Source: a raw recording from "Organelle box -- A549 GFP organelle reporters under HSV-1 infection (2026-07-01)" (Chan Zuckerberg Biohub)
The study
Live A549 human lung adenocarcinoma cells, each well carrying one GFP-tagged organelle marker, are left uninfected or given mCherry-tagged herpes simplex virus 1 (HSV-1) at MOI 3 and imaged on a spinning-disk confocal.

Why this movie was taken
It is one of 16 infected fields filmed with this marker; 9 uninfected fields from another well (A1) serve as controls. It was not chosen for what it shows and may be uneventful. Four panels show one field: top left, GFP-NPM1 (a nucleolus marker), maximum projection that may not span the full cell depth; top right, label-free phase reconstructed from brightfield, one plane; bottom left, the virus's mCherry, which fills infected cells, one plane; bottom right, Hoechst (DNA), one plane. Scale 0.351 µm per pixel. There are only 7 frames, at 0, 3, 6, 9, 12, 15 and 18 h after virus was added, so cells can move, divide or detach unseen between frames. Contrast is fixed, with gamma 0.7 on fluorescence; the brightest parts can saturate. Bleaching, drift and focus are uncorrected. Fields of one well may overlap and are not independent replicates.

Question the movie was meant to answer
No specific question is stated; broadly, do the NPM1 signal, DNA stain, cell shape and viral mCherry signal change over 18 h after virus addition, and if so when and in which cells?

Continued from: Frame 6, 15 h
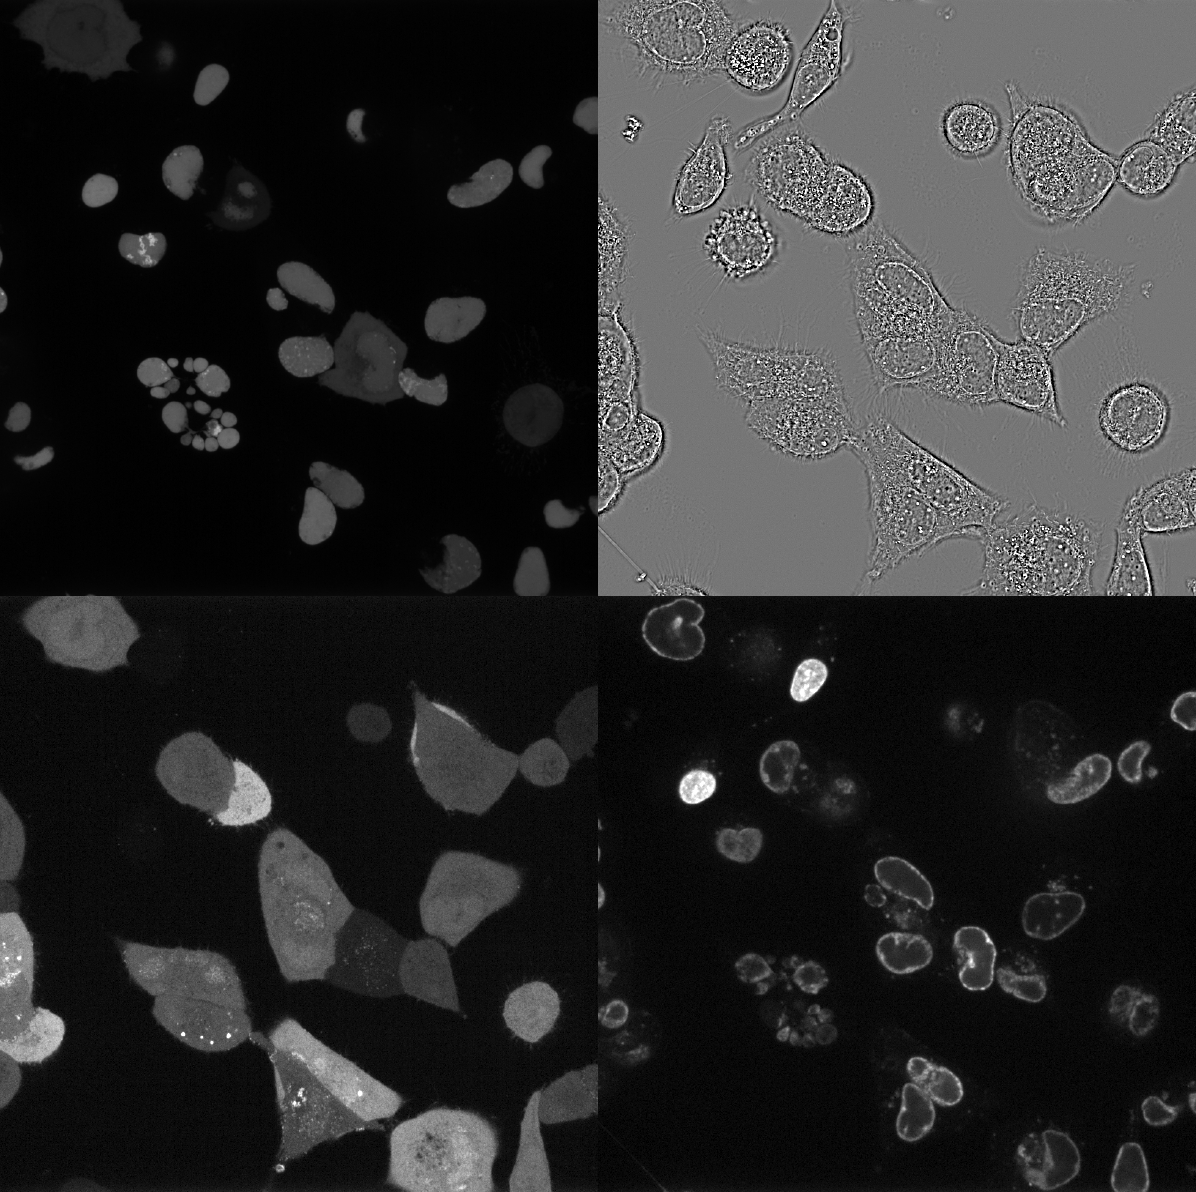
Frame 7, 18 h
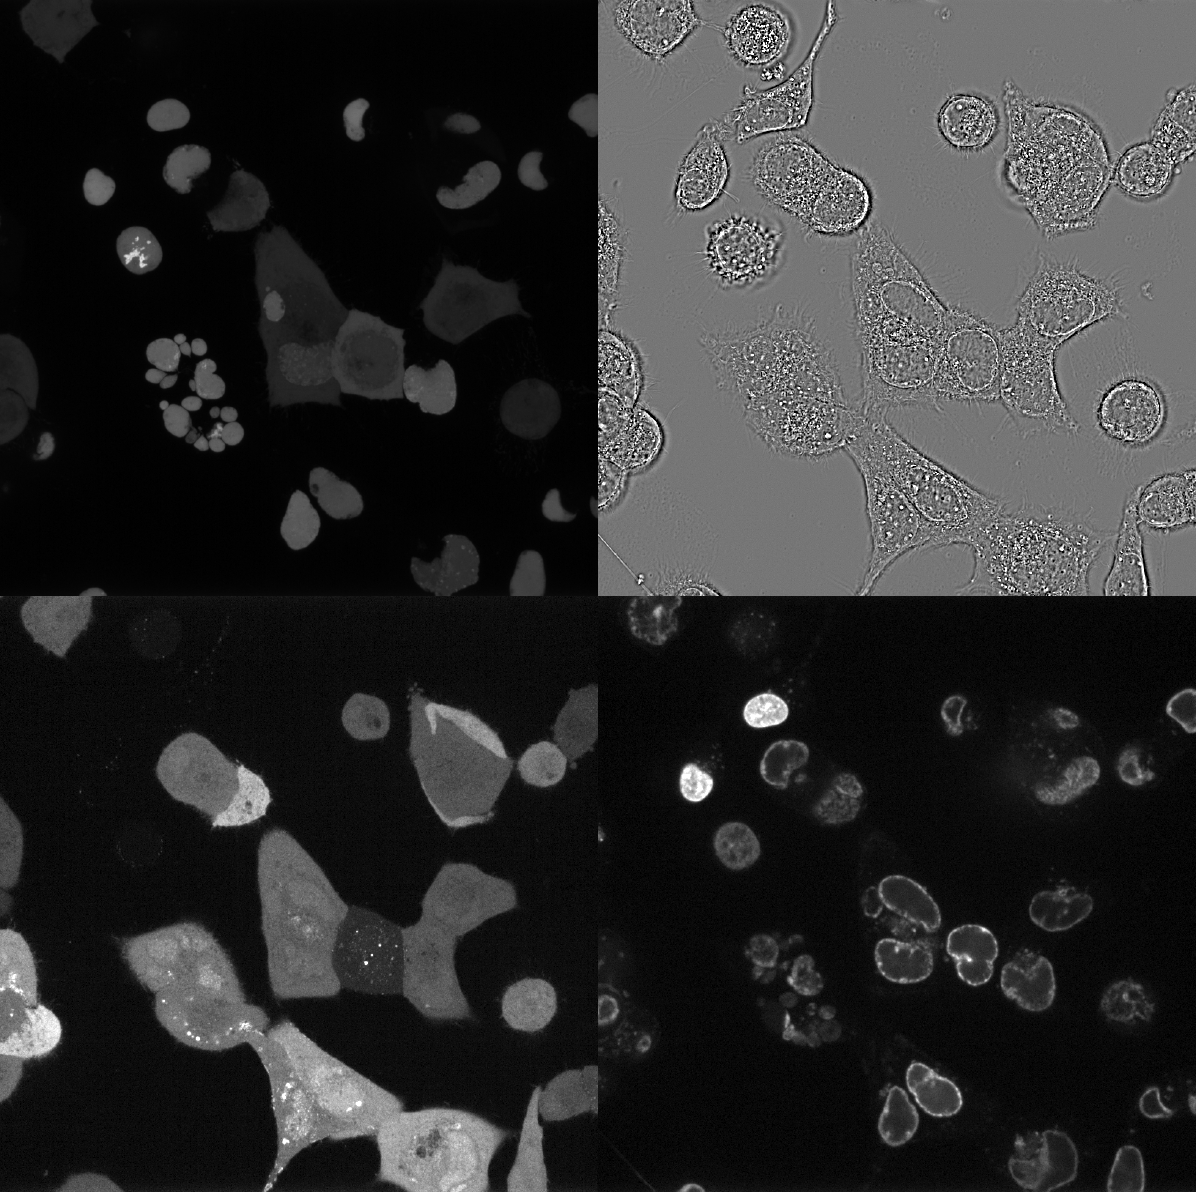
NPM1 confinement is now failing in more infected cells, about twice as many as at 15 h, and nucleus by nucleus. In the large central cell, GFP-NPM1 fills the cytoplasm and the upper nucleus is dimmer than it, while the lower one stays brighter and a small micronucleus remains brightest. Such unequal loss inside one cytoplasm favours local envelope or pore failure over a cell-wide transport change, though neither is proven. Nuclei have fallen below their cytoplasm in the weakly expressing neighbour that leaked by 15 h and in a newly leaky cell to its right.

Chromatin deteriorates later in some cells: the leaky upper-edge cell has contracted, its smooth Hoechst rim now ragged clumps, whereas newly leaky cells keep rims.

Two neighbours to the right now match in mCherry because the dimmer one has caught up, but cytoplasmic GFP stays in one, arguing against free mixing of their contents. The bright crescents have broadened, carry faint GFP-NPM1, and a second rimmed nucleus now shows within them, so that cell is probably alive and wrapped over or around its neighbour rather than collapsed. The blebbing cell, weakly mCherry-positive, still retains NPM1 patches. The Hoechst-bright cells remain mCherry-negative and one has moved, yet their NPM1 is diffuse. Uninfected nuclei still hold bright nucleoli at 18 h, so these two may be infected without detectable reporter, or affected by something else in this well.

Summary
HSV-1 replicates in the nucleus, where host cells build ribosomes, and these A549 cells lost nucleolar organisation as infection progressed. At 0 h, NPM1 filled large nucleoli and viral mCherry was undetectable. By 3 h, NPM1 had begun leaving nucleoli and some cells were contracting. Reporter became clear in three cells at 6 h, with Hoechst-stained DNA pushed into rims around paler interiors, probably by viral replication compartments. By 9 h about half the nuclei lay in mCherry-positive cells, and a cell with a budded nucleus had become two multinucleated bodies, whose origin was unseen. Most cells expressed mCherry by 12 h, at different levels. From 12 h, NPM1 also entered the cytoplasm of rimmed, nucleolus-free cells, one at first, about four at 15 h and roughly twice that at 18 h, often while DNA rims persisted, so nuclear confinement can fail before chromatin visibly disintegrates. Many cells remained attached. A blebbing, weakly mCherry-positive cell kept NPM1 patches, and two Hoechst-bright cells stayed mCherry-negative, so the population never became uniform.

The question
All four features changed, in a repeatable order. NPM1 redistribution and early contraction came first (3 h), before reporter; mCherry and DNA rims followed in three cells (6 h) and spread (9–12 h); cytoplasmic NPM1 in remodelled cells came later (12–18 h). Central-cluster cells at 9–12 h show that remodelling can precede detectable reporter. Three uninfected fields kept bright nucleoli and textured chromatin for 18 h, stayed spread and grew more crowded, while two other infected fields repeated the loss of nucleoli, the contraction and the reporter rise. The changes therefore belong to the infected well rather than to light, Hoechst or time in culture. Because infected and control cells sit in single, separate wells, a well effect other than virus is not strictly excluded. Cause in mCherry-negative cells is least certain: the Hoechst-bright pair lost nucleolar NPM1 without ever showing reporter, whereas a similar uninfected pair kept it. Three-hour gaps blur order and identity.

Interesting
1. Several leaky nuclei end up dimmer for NPM1 than their own cytoplasm: the upper-edge cell at 15 h, and the weakly expressing central cell and a cell to its right at 18 h. A micronucleus beside them stays brighter than its leaky main nuclei. Simple leakage should equalise pools, so cytoplasmic retention, export, exclusion by replication compartments or selective envelope change may contribute. The pattern is clear, the mechanism uncertain. Test with an inert nuclear reporter, lamin and pore markers, export inhibition and optical sections.

2. Cells repeatedly nest: one sits inside a bright cell at 9 h, and bright crescents flank a dimmer neighbour at 12–18 h. At 18 h a second nucleus appears within the crescents, so the bright cell is probably intact and wrapped over or around the other. Engulfment could alter viral spread, but overlap is equally possible. Moderate confidence in the contacts, low in engulfment. Test with membrane labels, z-stacks and minute-scale imaging.

3. Two right-central neighbours match in mCherry at 18 h, while cytoplasmic NPM1 stays in one. The dimmer cell rose to meet a steady partner, so coincidental expression is enough. NPM1 binds RNA and oligomerises, so it could be retained despite a cytoplasmic bridge, and fusion is not ruled out. Low confidence; photobleach mCherry in one cell and measure its neighbour's loss.

